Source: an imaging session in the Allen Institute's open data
# A sprinting mouse's visual cortex falls quiet on a blank screen and doubles its response to patterns

This mouse did not stroll. In one hour on a wheel it made 425 sprints, typically lasting 3 seconds and peaking near 60 cm/s, with pauses between them. It sprinted during every kind of stimulus, so the same patch of visual cortex can be compared hundreds of times in motion and at rest.

Running had two opposite effects on its excitatory cells. When the screen was blank, running halved their activity. When the screen held a pattern, even a few flashing spots, running roughly doubled it. In the resting mouse, vision changed which cells fired but changed the total only modestly. In the running mouse, the total told plainly whether there was anything to see. Two small groups of cells stood out: one was most active when nothing was happening, and the other marked the eye movements that often accompanied starts and stops.

## The circuit and the experiment

Layer 2/3 of primary visual cortex (V1) receives visual signals from layer 4 and the thalamus and passes them to higher visual areas. Its excitatory pyramidal cells fire sparsely, each to particular features in a small part of the scene, its receptive field. Local inhibitory cells restrain them. Among these, somatostatin cells favour large stimuli, and VIP cells inhibit the somatostatin cells. Both kinds respond to locomotion.

The recording, from the Allen Institute's V1 Deep Dive project, covers six planes between 146 and 226 µm deep, in upper layer 2/3 of a 101-day-old male. Excitatory cells carried the calcium indicator GCaMP6s and were imaged six times a second. Many appeared in more than one plane, and counting each once reduced 2,285 outlines to about 1,530 cells. "Activity" below means the rate of calcium events weighted by their size, an indirect measure of firing. Its faintest events include some glow from the surrounding axons and dendrites, the neuropil. Inhibitory cells were not recorded, so every mechanism offered here is an inference.

The head-fixed mouse had no task. It saw drifting gratings that either filled the screen or sat in a 30° window, sparse bright and dark spots, natural images, a 30-second film repeated 30 times, and five minutes of plain grey. It ran (above 5 cm/s) for 53% of the time and was still (below 1 cm/s) for 40%.

The cells had the usual visual properties. Of the whole population, 44% distinguished among the gratings and 86% responded repeatably to the film. Spots mapped a receptive field in 58% once gaze was allowed for, or 38% counting only clear events with the neuropil removed. Bright spots were the best stimulus for 63% of the mapped cells.

## 1. The screen decides the sign of running's effect

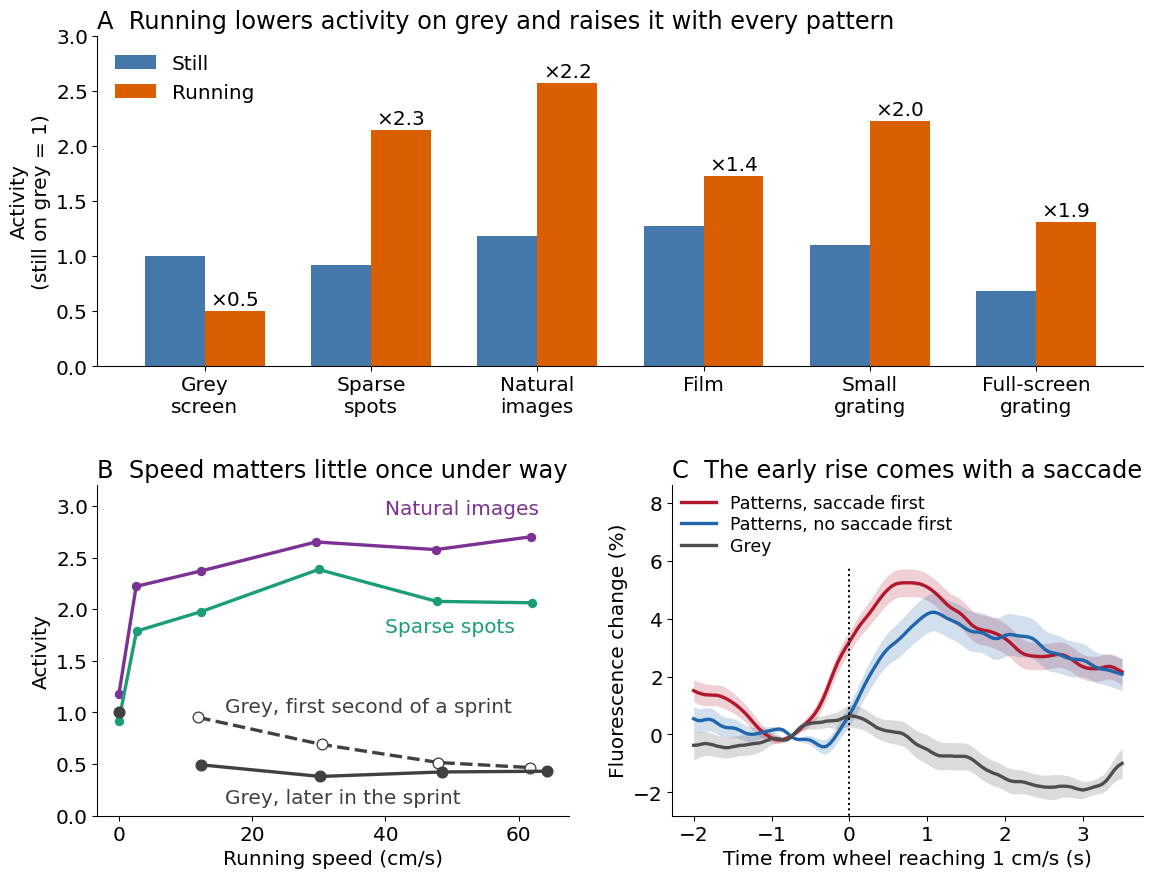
On grey, activity during running was 0.51 times its level at rest (panel A). Shifting the running record in time gave chance ratios of 0.89 to 1.13. The ratio was 2.3 with sparse spots, 2.2 with natural images, about 2 during gratings and 1.4 during the film.

Taken one at a time, 41% of cells were significantly suppressed on grey and only 1% were enhanced, whereas with spots 80% were enhanced and 0.5% suppressed. Chance would give 2.5% in each direction. Counting only clear events with the neuropil removed, the shares were smaller but still lopsided: 22% against 2% on grey, and 49% against 1% with spots. By that stricter measure, running went with both less activity on grey and more with spots in two thirds of cells. About 70% of cells gave no large calcium transient at all in the five minutes of grey.

At rest, the five kinds of pattern left total activity between 0.7 and 1.3 times its level on grey (0.6 to 1.8 for large transients alone). During running they raised it to between 2.6 and about 5 times the running level on grey. The code improved as well. Given equally few trials of each kind to learn from, a readout identified which of 12 directions a full-screen grating moved in on 67% of held-out running trials and 53% of still trials.

The reversal appeared in all six planes. It was not slow drift, since brief grey intervals scattered through the hour gave a ratio of 0.55. Matching gaze position left it intact (0.49 on grey, 2.37 with spots). Matching pupil size, an index of arousal, weakened it only a little (0.56 and 1.97). Neuropil and brain movement are poor explanations too. With the neuropil signal fully subtracted, large calcium transients still fell on grey, from 0.37 to 0.08 per cell per minute, and rose with spots, from 0.44 to 1.17.

The boost is well known, but such one-sided suppression is less usual. A larger study found that running had weak, mixed effects on pyramidal cells on a grey screen, averaging near zero (Dipoppa and colleagues, Neuron, 2018). That study also found that running excited most somatostatin and VIP cells on grey. A plausible reading is that inhibition wins when visual drive is absent, while stronger visual input wins when it is present.

## 2. The boost acts like a switch, and the suppression takes a second to build

With spots or images, about two thirds or more of the boost was already present at 1 to 5 cm/s, and it grew no further beyond about 30 cm/s (panel B). The suppression on grey came on more slowly. Activity was down by 6% in the first 0.3 seconds of a sprint, by 28% in the next 0.3 seconds and by 58% after one second.

From then on, speed hardly mattered. Activity was down by 51% at 5 to 20 cm/s and by 57% above 55 cm/s. Nearly every sprint on grey was fast, so the low speeds come mostly from braking, and the effect of a steady walk is unknown.

The two effects were weakly related across cells. A cell's change on grey hardly predicted its change with spots (rank correlation 0.07), whereas its changes with spots and with images agreed better (0.31). Sparse firing on grey hides some of the link between grey and spots, which reached 0.28 in the quarter of cells with the strongest signals. Dipoppa and colleagues found baseline and visual effects to be unrelated.

One simple account is that running raises the threshold and steepens the response, so that weak inputs vanish and strong ones grow. The data only partly fit. A spot in the centre of a cell's receptive field drove 2.7 times more activity during running. But when no spot lay within two spot widths of that centre, running still multiplied activity by 2.3, although it halved the same cells' activity on grey. Faint receptive-field fringes or lingering responses could contribute. My guess is that two processes are at work: a quick gain that any ongoing visual stimulation enables, and a slower suppression.

## 3. The cortex leads the wheel mainly when the eye moves first

In 127 starts from rest during patterned stimuli, population fluorescence had made about 40% of its rise by the time the wheel reached 1 cm/s. This lead went with saccades, rapid jumps of the eye (panel C). In the 56 starts preceded by a saccade, 61% of the rise came early, and its steep part followed the eye movement. In the other 71 starts only 16% did. Timed from the wheel's first faint twitch, starts without a saccade showed no measurable lead. The early rise therefore looks like a response to the saccade, and nothing here suggests that these cells planned the run.

On grey, fluorescence rose by about 1% before a start and then fell below its resting level. This rests on only about 20 starts, and the early bump vanished when the neuropil was removed, so it probably arose in axons and dendrites. The sequence does resemble voltage imaging in which V1 first depolarises and then hyperpolarises with arousal (Shimaoka and colleagues, Cell Reports, 2018).

The sprints were not wholly self-timed. The mouse was running on 93% of repeats at one moment of the film and on 20% at another, where chance extremes would be about 70% and 30%. Position in the film explained 13% of the variance in speed, against 3% by chance. Part of the film's repeatable neural response may thus be repeatable behaviour. Comparing running with rest at the same moments of the film still gave a boost of 1.45.

## 4. A few cells are most active when nothing happens

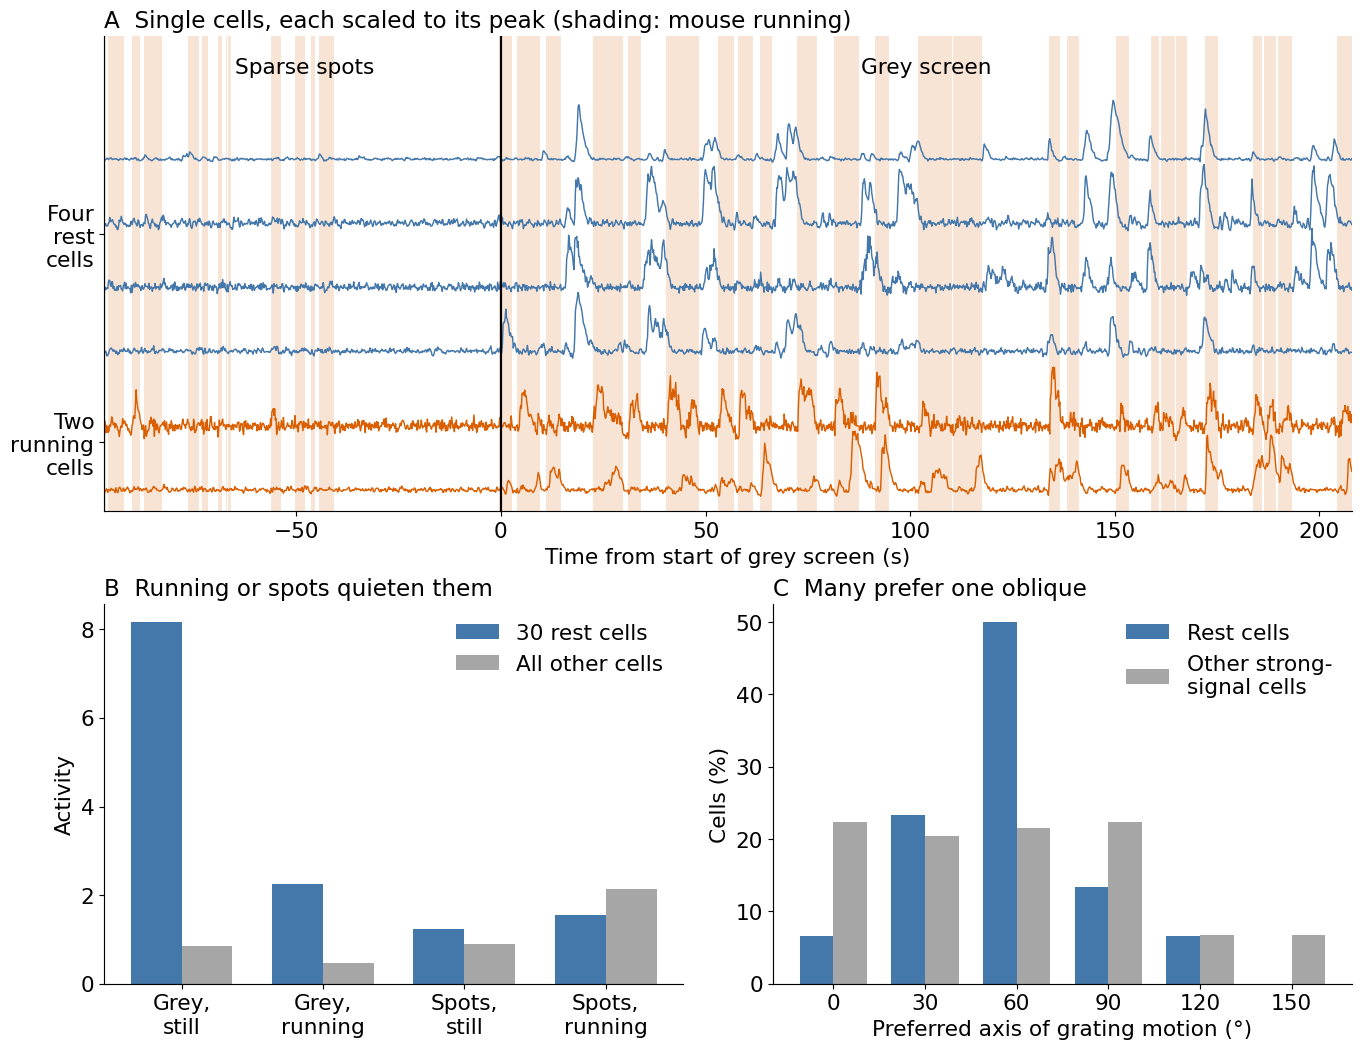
Spontaneous activity was very unevenly shared. The 30 cells most active at rest in one half of the grey period were almost ten times as active as the others in the other half. These "rest cells", 2% of the population, supplied about 16% of resting activity, much as the busiest 30 did during spots, images or the film. They were scattered across the field and through all six planes. They came on within about a second of a stop and faded within about a second of a start.

Running cut their activity by 72%. They do not account for the general suppression, because the remaining cells also fell by 45%. More surprisingly, sparse spots cut their activity by 85% even while the mouse stayed still (panel B). Virtually all were quieter with spots, though only about six of the screen's 112 squares were bright or dark at a time. The difference held at matched pupil size, and other cells with equally strong signals showed no such drop.

Rest cells were not blind: 26 of the 30 responded repeatably to the film. Only a minority had a receptive field for spots, however, against 57% of the comparison cells. They also shared a taste in gratings. Twenty-two preferred motion along an oblique axis between 15° and 75°, compared with 42% of other cells with strong signals (panel C). I chose that range after seeing the data, but the bias appeared with both sizes of grating.

One explanation is an excitable, similarly tuned subnetwork that fires whenever inhibition relaxes. Spots would then recruit inhibition without exciting these cells. Against a tightly bound assembly, their average pairwise correlation at rest was only 0.04. A duller explanation is that they saw something real, such as an oblique whisker or a faint reflection, which the recording cannot exclude. An after-effect of the gratings is unlikely, because they were already highly active before the first stimulus.

A very few cells did the opposite. Only three were both strongly active during running on grey and at least three times more active than at rest. The two clearest increased more than twentyfold (panel A, orange). One followed the sprints closely, correlating at 0.58 with speed. The other fired during sprints on grey but hardly at all during sprints with spots, although it responded very repeatably to the film. It may combine a movement signal with suppression by visual contrast.

## 5. Spontaneous activity only faintly echoes evoked activity

Pyramidal cells with similar tuning are known to connect preferentially, so they might be expected to fire together without a stimulus. They did so only weakly. Among the 150 cells most active on grey, similarity of visual responses predicted shared spontaneous fluctuations with correlations of about 0.1 for gratings and images and 0.07 for the film. Shuffles stayed below about 0.025. These values exclude close neighbours and discount running, pupil size and population-wide swings. Five minutes of sparse firing understates the resemblance: for gratings it was 0.02 over all cells but 0.2 among the 50 most active.

The busiest cells also differed between conditions. A cell's resting activity on grey said little about its activity during any pattern, with rank correlations from 0.05 for natural images to about 0.2 for gratings and the film. But the patterns agreed no better with one another (0.05 to 0.27 at rest). Each kind of screen, grey included, favoured its own cast of cells, as expected if pyramidal cells are narrowly selective.

## 6. Saccades bracket the sprints, and deeper cells report their direction

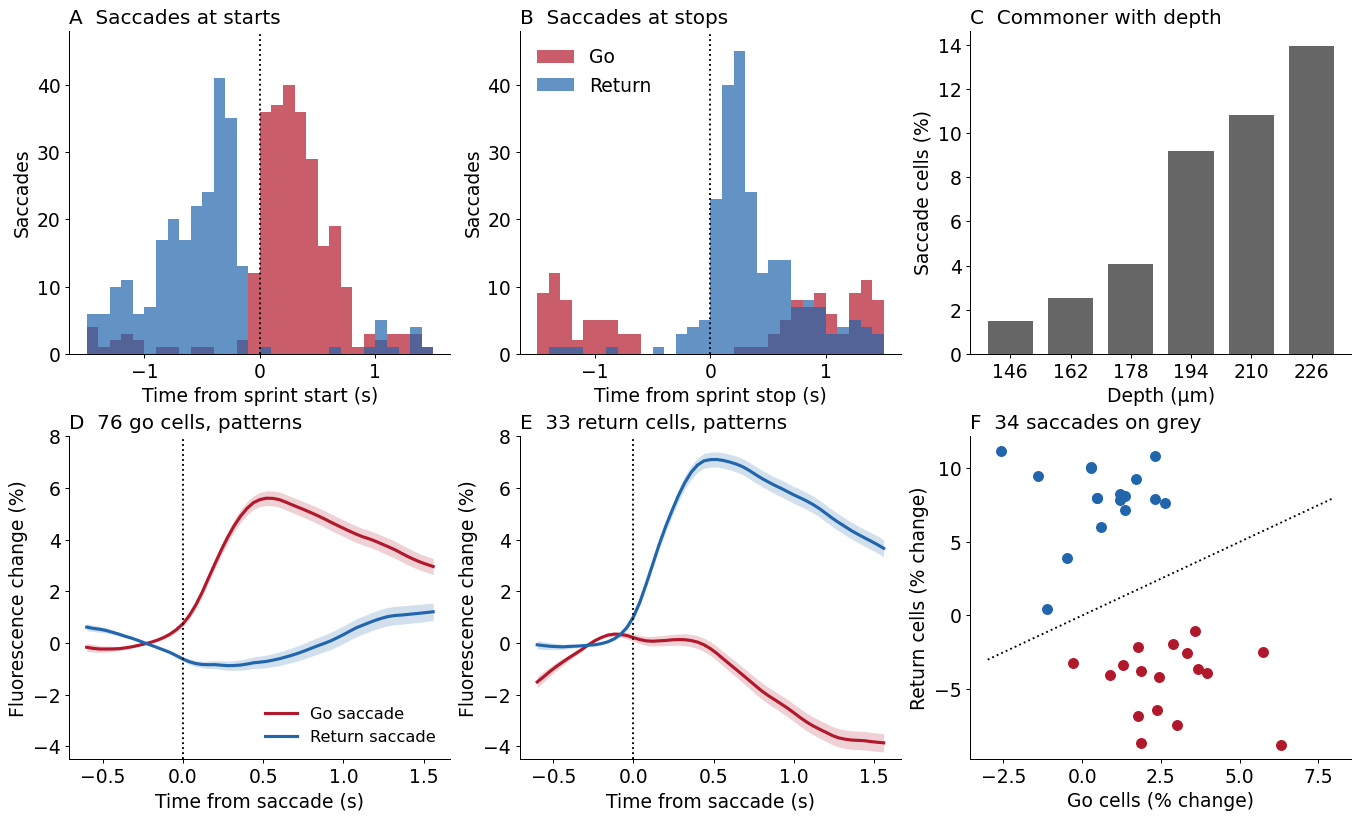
The eye made 633 horizontal saccades, typically of about one spot width or roughly 10°, and their direction was tied to the legs. Of 301 saccades in one direction, here called "go" saccades, 78% fell around the start of a sprint, against 15% by chance. Of 332 "return" saccades in the opposite direction, 95% occurred while the wheel was nearly still, usually just after a stop or just before the next start (panels A and B). Receptive fields travelled across the screen with the eye.

During visual stimulation, 109 cells (7%) responded selectively to one direction, where shuffled directions yielded fewer than one cell on average. Of these, 76 preferred go saccades and 33 preferred return saccades. Their fluorescence peaked about half a second after the eye moved (panels D and E).

Image motion on the retina is unlikely to be the whole cause. The same cells, chosen without using the grey period, correctly signalled the direction of all 34 saccades made on grey (panel F). Starting and stopping explain part of this, since most stops without a saccade also read as "return". But on grey, go cells brightened by 2.7% with a saccade and by 0.2% at starts without one. Return cells were more mixed, brightening by 7.9% with a saccade and by 4.2% at stops without one.

These cells became much commoner over just 80 µm, from 1.5% of cells at 146 µm to 14% at 226 µm (panel C). The gradient held among cells of similar signal quality. It also held after full neuropil subtraction, which left 57 selective cells. Counting responses to either saccade direction, after allowing for starts and stops, gave a shallower rise, from 8% to 15%. Selectivity for grating direction also rose with depth, but only from 18% to 31%.

Other work shows that the pulvinar, a higher-order nucleus of the thalamus, sends V1 a non-visual signal specific to saccade direction, and that deeper layers discriminate saccades better (Miura and Scanziani, Nature, 2022). That input is a plausible source here, although the edges of the screen also move across the retina with each saccade.

## 7. A large grating cuts the response short, even at a sprint

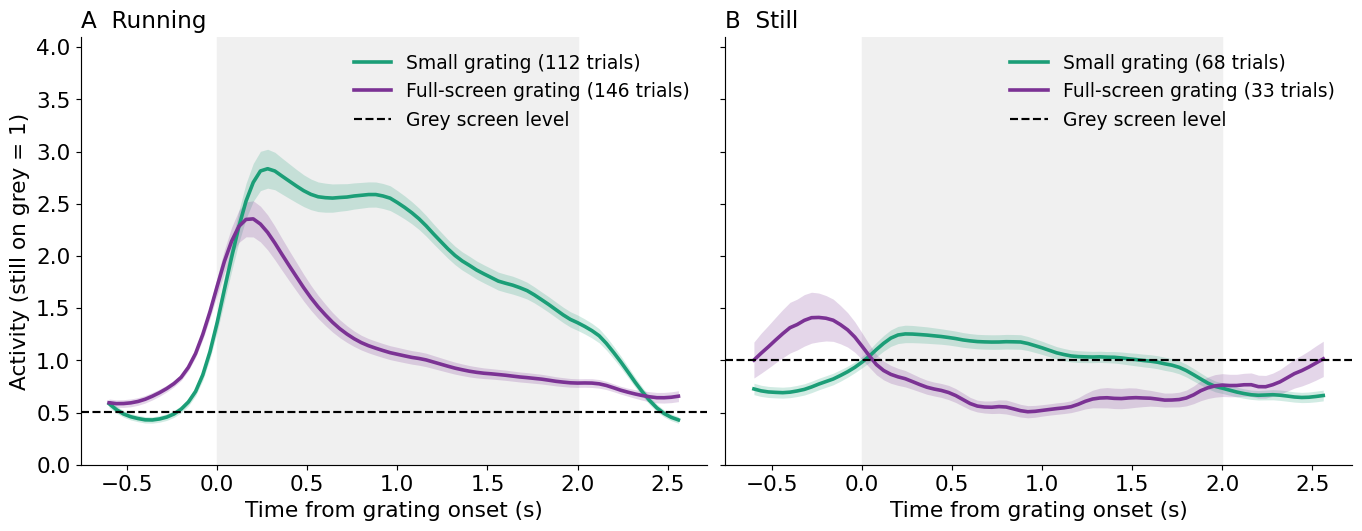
Enlarging a grating from 30° to the full screen reduced activity, the familiar effect called surround suppression. The sizes were shown in separate blocks, and the effect held in both orders. During running, 79% of cells were more active with the small grating. The suppression took time to build. In the first half second the full-screen grating evoked 89% as much activity as the small one, but in the second half of the two-second presentation it evoked only 46%. The rise just before onset in the figure arises because calcium events are dated about 0.2 seconds early.

Running has been reported to weaken surround suppression (Ayaz and colleagues, Current Biology, 2013). In terms of total activity it did not do so here. The ratio of full-screen to small-grating activity was 0.60 during running (95% interval 0.53 to 0.69) and 0.63 at rest (0.57 to 0.71). Measured against the grey screen, the picture is closer to that report. At rest a full-screen grating pushed the population about 30% below its grey level, whereas during running it held the population at 2.6 times that level.

Somatostatin cells, which pool excitation over a wide area, are the probable source of the delayed suppression. The mouse also slowed from 28 to 21 cm/s on average when a full-screen grating appeared, and did not slow for the small one. That change is too small to matter much, given how flat the boost was across those speeds.

## What this session suggests

In this one mouse, upper layer 2/3 worked in two modes and switched between them every few seconds. At rest, a small set of cells supplied a sixth of the activity on a blank screen, and a pattern quietened them while recruiting others. During a sprint the background fell away and visual responses doubled, while a minority of cells marked the accompanying jumps of gaze. Whether the strong suppression belongs to this depth, to this animal or to sprinting itself is something one session cannot settle.

